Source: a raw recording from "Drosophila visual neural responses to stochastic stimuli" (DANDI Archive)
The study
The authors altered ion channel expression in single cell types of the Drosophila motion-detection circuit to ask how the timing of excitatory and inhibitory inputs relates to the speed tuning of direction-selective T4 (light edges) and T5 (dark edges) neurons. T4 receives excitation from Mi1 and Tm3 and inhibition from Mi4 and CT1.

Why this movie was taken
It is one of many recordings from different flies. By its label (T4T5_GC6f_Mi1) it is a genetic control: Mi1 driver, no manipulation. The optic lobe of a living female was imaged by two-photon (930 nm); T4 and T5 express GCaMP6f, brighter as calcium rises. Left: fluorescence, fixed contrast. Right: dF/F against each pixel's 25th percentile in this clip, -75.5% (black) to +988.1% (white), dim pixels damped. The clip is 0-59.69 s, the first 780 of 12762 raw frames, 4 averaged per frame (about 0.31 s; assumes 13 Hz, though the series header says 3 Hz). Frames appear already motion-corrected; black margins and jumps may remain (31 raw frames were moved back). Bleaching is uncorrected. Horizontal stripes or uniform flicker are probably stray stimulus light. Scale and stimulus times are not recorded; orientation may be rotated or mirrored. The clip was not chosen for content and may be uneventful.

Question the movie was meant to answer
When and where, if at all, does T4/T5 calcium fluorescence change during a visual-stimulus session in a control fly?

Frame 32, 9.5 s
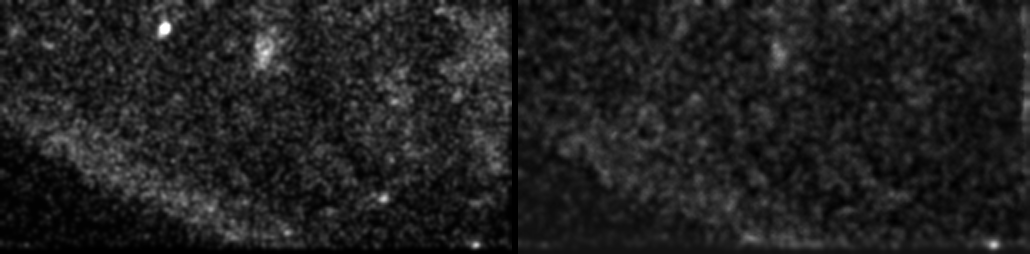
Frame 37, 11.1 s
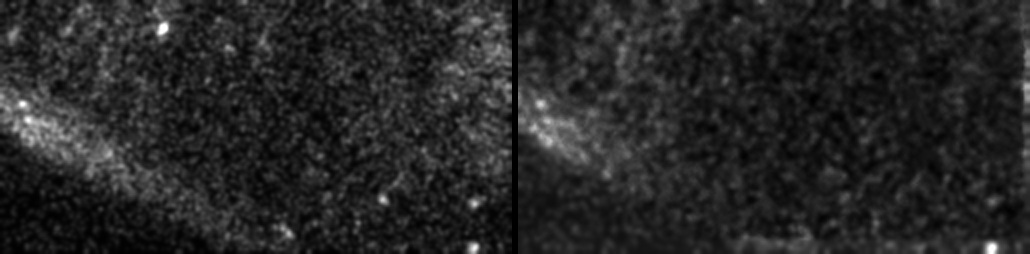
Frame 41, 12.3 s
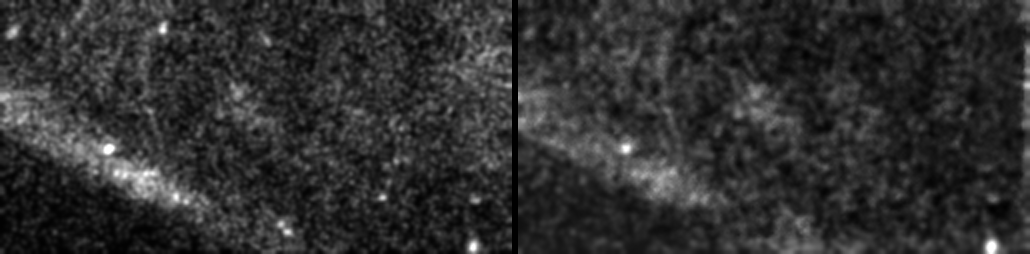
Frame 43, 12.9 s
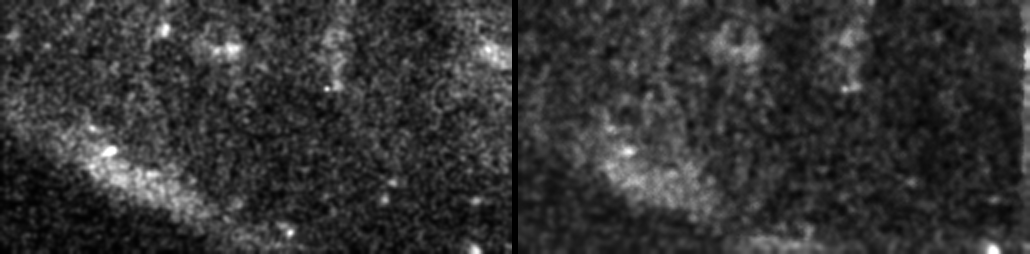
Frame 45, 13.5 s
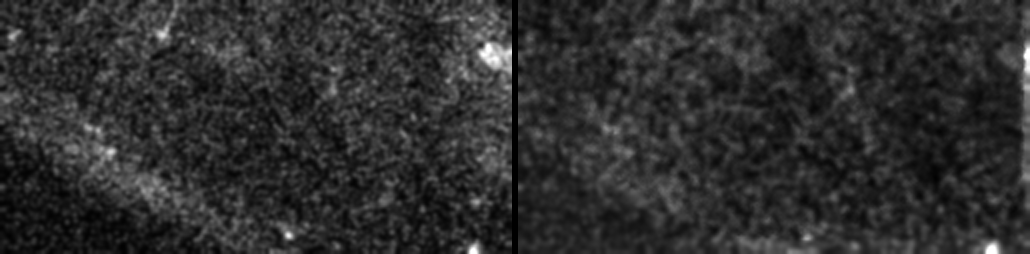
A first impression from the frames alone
Response delays in the first two brightenings look like mirror images, except in the band's early and outer parts. Measured from the onset of stray light (about 8.6 and 32.3 s), the early deep cluster at about 1 s becomes a late upper-margin response at about 5 s, the deep sweep at about 3-4 s becomes about 1-3 s, and mid-band at about 4 s becomes about 1.5 s. Each pair adds to roughly 5-6 s, close to the duration of the light rise. A bright edge crossing the same receptive fields in opposite directions would do this (inference). The band's early middle and lower-end component has no late mirror partner, and its outer end does not mirror either. Those exceptions could mark direction-selective or latency effects.

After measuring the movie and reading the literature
Mirror-image response timing, clear in three other flies
In three of the five flies that responded, places in the motion-vision centre that light up late in one brightening light up early in the next, as if a bright edge crossed the view one way and then back, but this clip on its own does not show that as an overall pattern.

T4 and T5 cells tile visual space, and each answers when an edge reaches its small receptive field. If a bright edge crosses the screen and later returns, a cell reached late on the first sweep should be reached early on the second, and its two delays should add to a constant. The first reader proposed this from still frames.

The test that the claim needs comes out against it in this movie. Across blocks, timing in the two rises correlates positively, not negatively, in all 12 combinations of window and threshold (rho 0.18-0.36). The bright outer band dominates and keeps its order. Of 11 hand-drawn sites, 7 have peaks with the expected sum, but 5 of those share nearly one latency and prove nothing; one site, perhaps two, moves the right way. One of the reader's three pairs joins two different places.

The mirror is nevertheless clear elsewhere. Three of five responding flies give negative correlations in all 12 combinations (-0.37 to -0.96), with sums near 46.5 s; only one is an Mi1 control. A fourth, 15983294, mirrors only in narrow windows, and the CT1-tetanus fly has no usable responses. Dark edges mirror in four flies. In five of five responding flies the start of rise 3 resembles rise 1 more than rise 2, as alternation predicts.

What is seen is timing and gradual light ramps, on the same schedule in these flies. That edges moved in opposite directions is inferred, and most likely, because stimulus records are missing. Averaging over cycles, the reader's own proposed test, cannot be done in one minute.

The exceptions are partly real. The outer band's early component has almost no partner here and little in 15983366; the lower band's partner is reduced, not absent. Adjacent lobula plate layers prefer opposite directions (PMC5582866), so direction selectivity could explain it, but no preference was measured. The component often returns weaker in rise 3, so adaptation remains possible, as do reflections and an oblique edge.

Could processing create this? Averaging four raw frames limits timing to about 0.3 s and blurs the small differences in this movie, which may hide a mirror but would not invent one. The clip ends 2.8 s into rise 3. Shifts of misaligned frames fall outside the rises, a single image plane cannot trade response time between sweeps, and display scaling does not move peaks.

The nearest work opened, PMC8769539, already maps T4/T5 receptive fields to anatomy using edges; PMC13211874 describes edge stimuli opening each recording. The source paper could not be opened. What remains is a way to recover missing stimulus timing, not new biology.

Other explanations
1. Same order in both rises (fixed latency or travelling wave). For the main movie and its band this fits as well or better (0.56 vs 0.32). For three other flies it is contradicted. About 5% as the general account.
2. Reader's selection of matching times: explains the deep-cluster/upper-margin pair and much of the main-movie impression; cannot produce the three-fly result.
3. Stray light in the pixels: raw and background-subtracted signals agree in those flies, and local responses end while the light stays on. About 2%.
4. Motion, projection, averaging: about 1%.
5. Edge on an oblique or different axis in one rise: could explain the weak mirror in the main movie and 15983294, but the shared schedule and clean mirrors elsewhere make it less likely; about 5%.
6. For the exceptions: screen reflections, a second receptive-field location, an oblique axis, or adaptation. Rise 3 restores the early component at most sites, often weaker (outer band 30-89 vs 51-126; 15983294 deep a 27-271 vs 254-432), so adaptation is not excluded. Together about 45%.

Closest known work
Nearest: PMC8769539 (passages opened): GCaMP6f in T4/T5, ON and OFF edges in four or eight directions, receptive fields linked to anatomical position. Same: retinotopic T4/T5 and moving edges. Differs: no sum of delays over opposite sweeps in the passages read. Left as new: only the timing readout and the recovered stimulus schedule.
PMC13211874 (passages opened): T4/T5 recordings always start with ON and OFF edges in four directions for ROI selection.
PMC5582866 (passages opened): layers with opposite preferred directions, selectivity about 0.8; T4 dendrites in the most proximal medulla layer.
PMC5047565 (passages opened): topographic activation of terminals by direction, with gratings.
PMC8371135 (passages opened): receptive fields of T5 inputs; not close.
PMC12488493 (abstract only): spatial organisation of T4/T5 tuning.

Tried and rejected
Whole-rise peak times: +0.27 main, -0.10 in 15983294. The narrower windows of a check were chosen after seeing this; a check tests four windows by three thresholds. Reversed pattern match: beats unreversed in 3 of 5 responding flies, ties in 15983294, loses in the main movie; in the non-responding CT1-TNT fly it still exceeds shuffle (0.27 vs 0.09), probably slow drift, so this test is not specific. Early rise-1 vs late rise-2 amplitude maps: 0.41, 0.37, 0.48 in Mi1 flies, -0.27 and -0.28 in the others; not a consistent partner. Band order: does not reverse. Ramp fits in other movies vary because dark areas contain tissue signal, so the shared schedule there is read from plots. Direction preference and multi-cycle averaging could not be tested.

